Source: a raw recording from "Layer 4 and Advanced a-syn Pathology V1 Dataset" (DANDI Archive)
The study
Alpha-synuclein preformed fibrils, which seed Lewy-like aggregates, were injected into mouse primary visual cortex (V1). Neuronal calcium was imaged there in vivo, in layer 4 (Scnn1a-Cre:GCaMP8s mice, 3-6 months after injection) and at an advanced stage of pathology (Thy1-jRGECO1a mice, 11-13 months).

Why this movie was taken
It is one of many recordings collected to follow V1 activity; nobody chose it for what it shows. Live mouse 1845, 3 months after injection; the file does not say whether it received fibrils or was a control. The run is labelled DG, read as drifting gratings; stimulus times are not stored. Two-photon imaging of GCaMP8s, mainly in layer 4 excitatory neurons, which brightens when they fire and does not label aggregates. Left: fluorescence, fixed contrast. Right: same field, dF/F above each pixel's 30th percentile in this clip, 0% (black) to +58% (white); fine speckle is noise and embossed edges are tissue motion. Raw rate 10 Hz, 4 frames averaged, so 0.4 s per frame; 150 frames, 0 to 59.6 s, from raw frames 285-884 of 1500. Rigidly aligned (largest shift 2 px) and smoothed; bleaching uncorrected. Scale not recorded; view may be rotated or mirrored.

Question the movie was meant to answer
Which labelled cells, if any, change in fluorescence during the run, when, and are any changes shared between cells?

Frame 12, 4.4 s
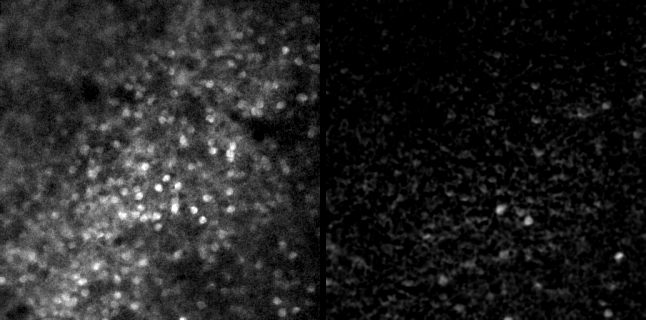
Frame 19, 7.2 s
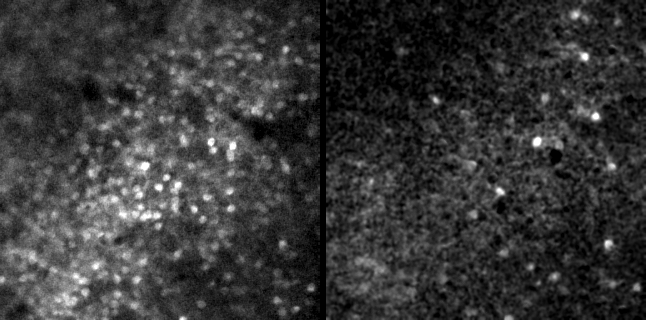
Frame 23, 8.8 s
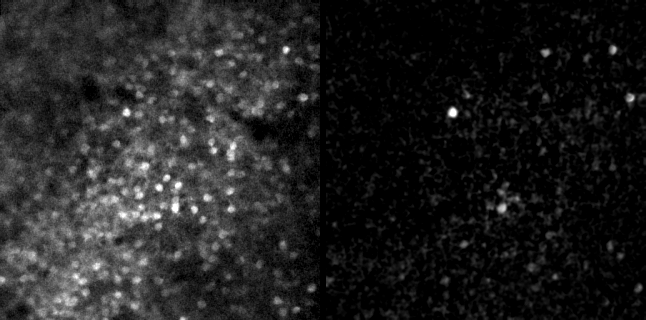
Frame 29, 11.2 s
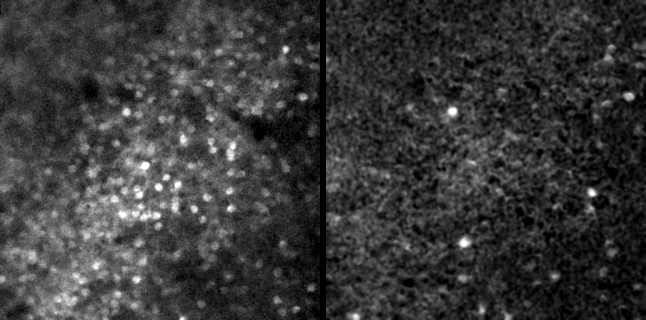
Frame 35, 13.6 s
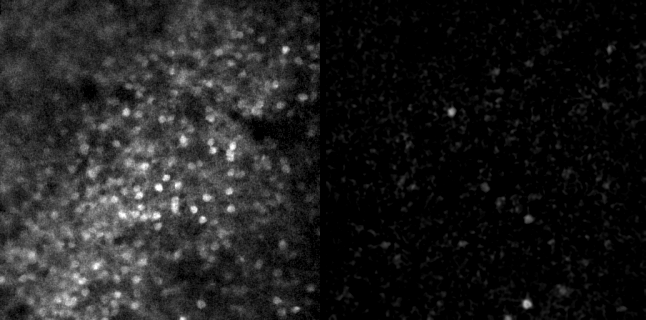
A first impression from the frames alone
The 4 s cycle recruits cells at two nearly opposite phases. According to the notes, about 32 of 267 measured cells follow a 4.0 s cycle after the field-wide signal is removed, in two groups almost half a cycle apart. The sheets agree. The sparse-side paced neuron is bright near 4.4, 8.4, 20.4, 24.8, 36.4, 40.8 and 52.4 s. A dense-group soma stands out near 38.8, 42.4, 50.8 and 54.4 s, roughly 2 s out of step, though also at 56.0 s. V1 cells are known to give onset or offset responses, so two phases could be grating onset and offset, grating and grey-screen cells, or cells driven then released from inhibition. The stimulus link is inferred because no times are stored.

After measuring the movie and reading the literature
One 4-second cycle with early and late cells
In one mouse's visual cortex many cells follow a 4-second rhythm, with some tending to rise about 1.2 to 1.6 seconds before others; the "nearly opposite" timing first reported arises mostly from subtracting the whole-field signal, and two separate groups are not established.

The question was whether layer 4 cells follow one 4 s cycle at two nearly opposite phases. The decisive test, alignment to stimulus times over all 1500 raw frames with a blank run, cannot be done here. Of the tests that can, the one for two modes came out against the claim: one mode is not rejected (p 0.19 unsubtracted, 0.074 after neuropil correction), and two components are preferred only under stronger subtraction.

The cycle itself is real. After neuropil correction 91 of 234 unsaturated somata lock to 4.0 s, against at most one at six neighbouring periods. The field as a whole shows it here and in three or four of five other runs. In-plane motion and additive light leak are unlikely. That a grating schedule drives it is inferred.

The opposition is mostly made by processing. Unsubtracted, none of 135 locked cells lies more than 1.5 s from the field peak, and one lies more than 1 s away. Regressing out the field signal yields two groups either side of it, and does the same to simulated cells with a single phase peak.

A smaller difference survives in this field. Phase in the first half of the clip predicts phase in the second (r 0.86, and 0.79 after removing local neuropil phase and position). Sorted on the first half and read on the second, without subtraction, 10 of 14 early cells rise most steeply at 1.2-2.4 s and 27 of 33 late cells at 3.2-4.0 s. The named sparse neuron is a strong late cell; the named dense soma peaks about 1.2-1.3 s earlier, more loosely. Pooled large events, however, are not phase-locked once neuropil is removed (p 0.64).

Could the excerpt or averaging have produced this? The clip holds 15 cycles from 600 of 1500 raw frames, and four-frame averaging limits timing to 0.4 s, so onset gaps are good to about one bin. Averaging cannot create a 4 s rhythm specific to one period or differing cell phases. Smoothing and out-of-focus light do mix neighbours, and display clipping removed 29 of 263 ROIs.

The likely biology is ordinary diversity of grating responses: sustained against transient, or a stimulus beginning and ending. Which one is untested. The spread repeats clearly in one of five other runs, the same mouse in the same month; it is weak in two and untestable in two, so nothing wider than one mouse is claimed. A spatial displacement of late cells in both runs is suggestive but may be neuropil. Fibril treatment is unknown.

The nearest opened paper images the same cell class with drifting gratings (PMC6971207). The record reports none of this, and no source paper was found.

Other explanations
1. Subtraction artefact alone: about 8%. For: a single phase gives opposite groups after field regression. In simulation local neuropil subtraction alone also widened phases (true spread 0 gave SD 0.23 s). Against: half-split r 0.86 with no subtraction, 0.79 after local neuropil phase and position.
2. Onset and offset cells: 45%, as above.
3. Sustained/ramping and transient responses, or latency and adaptation differences, to one edge: about 40%. For: waveforms differ in shape, continuum not excluded. Against: a gap of 1.2-1.6 s is long for latency alone.
4. F1 modulation by a 0.25 Hz drift or reversal: about 7%. Against: phases do not fill the cycle.
5. Release from inhibition: cannot be separated from 2.
6. Motion, focus or light leak: under 5%. In-plane shift lacks the cycle and modulation scales with brightness, but axial movement was not measurable.
7. Fibril pathology: cannot tell; treatment not stored.

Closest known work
Nearest opened: PMC6971207 (opened at passages), Scnn1a mouse V1 layer 4 calcium imaging with 3 s drifting gratings and 5 s grey; same cell class and stimulus kind; the passages read report no early/late classes. What is left as new is only the description of this timing spread in one mouse's fibril-study recordings. PMC4537103 (opened at passages): early and long-delayed V1 responses to a grating flash, contrasted there with the 'well-known OFF response'; layer 2/3, brief flashes, both in the same cells. PMC9072422 (opened at passages): luminance ON and OFF responses cluster in mouse V1; different stimulus and meaning. PMC7092962 (opened at passages): layer 4 grating responses, neuropil weights 0.35-0.72; no phase groups in the passages. PMC5519560 (opened at passages): grating-driven neuropil, more reliable than somata (abstract), like the field-wide cycle here. PMC8643497 (opened at passages): fibril-seeded somatosensory cortex, more activity and synchrony; no visual timing. PMC4923135 (not opened, search text only): global signal regression may create spurious negative correlations in fMRI.

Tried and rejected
Pooled event onsets: locked unsubtracted (p 0.008), not at weights 0.7 (p 0.64) or 1.0 (p 0.36), which goes against strong phase grouping of large transients. Stimulus-order recovery from cycle similarity: no lag stands out. Cross-run registration failed. Dense soma in left panel rejected as clipped. A single-phase surrogate for the half-split correlation was flawed: residuals summing to zero over cycles forced negative correlations and near-zero spread; not used as evidence. Silverman calibration poor. Not runnable: alignment to a stimulus log, all 1500 raw frames, blank-screen runs.

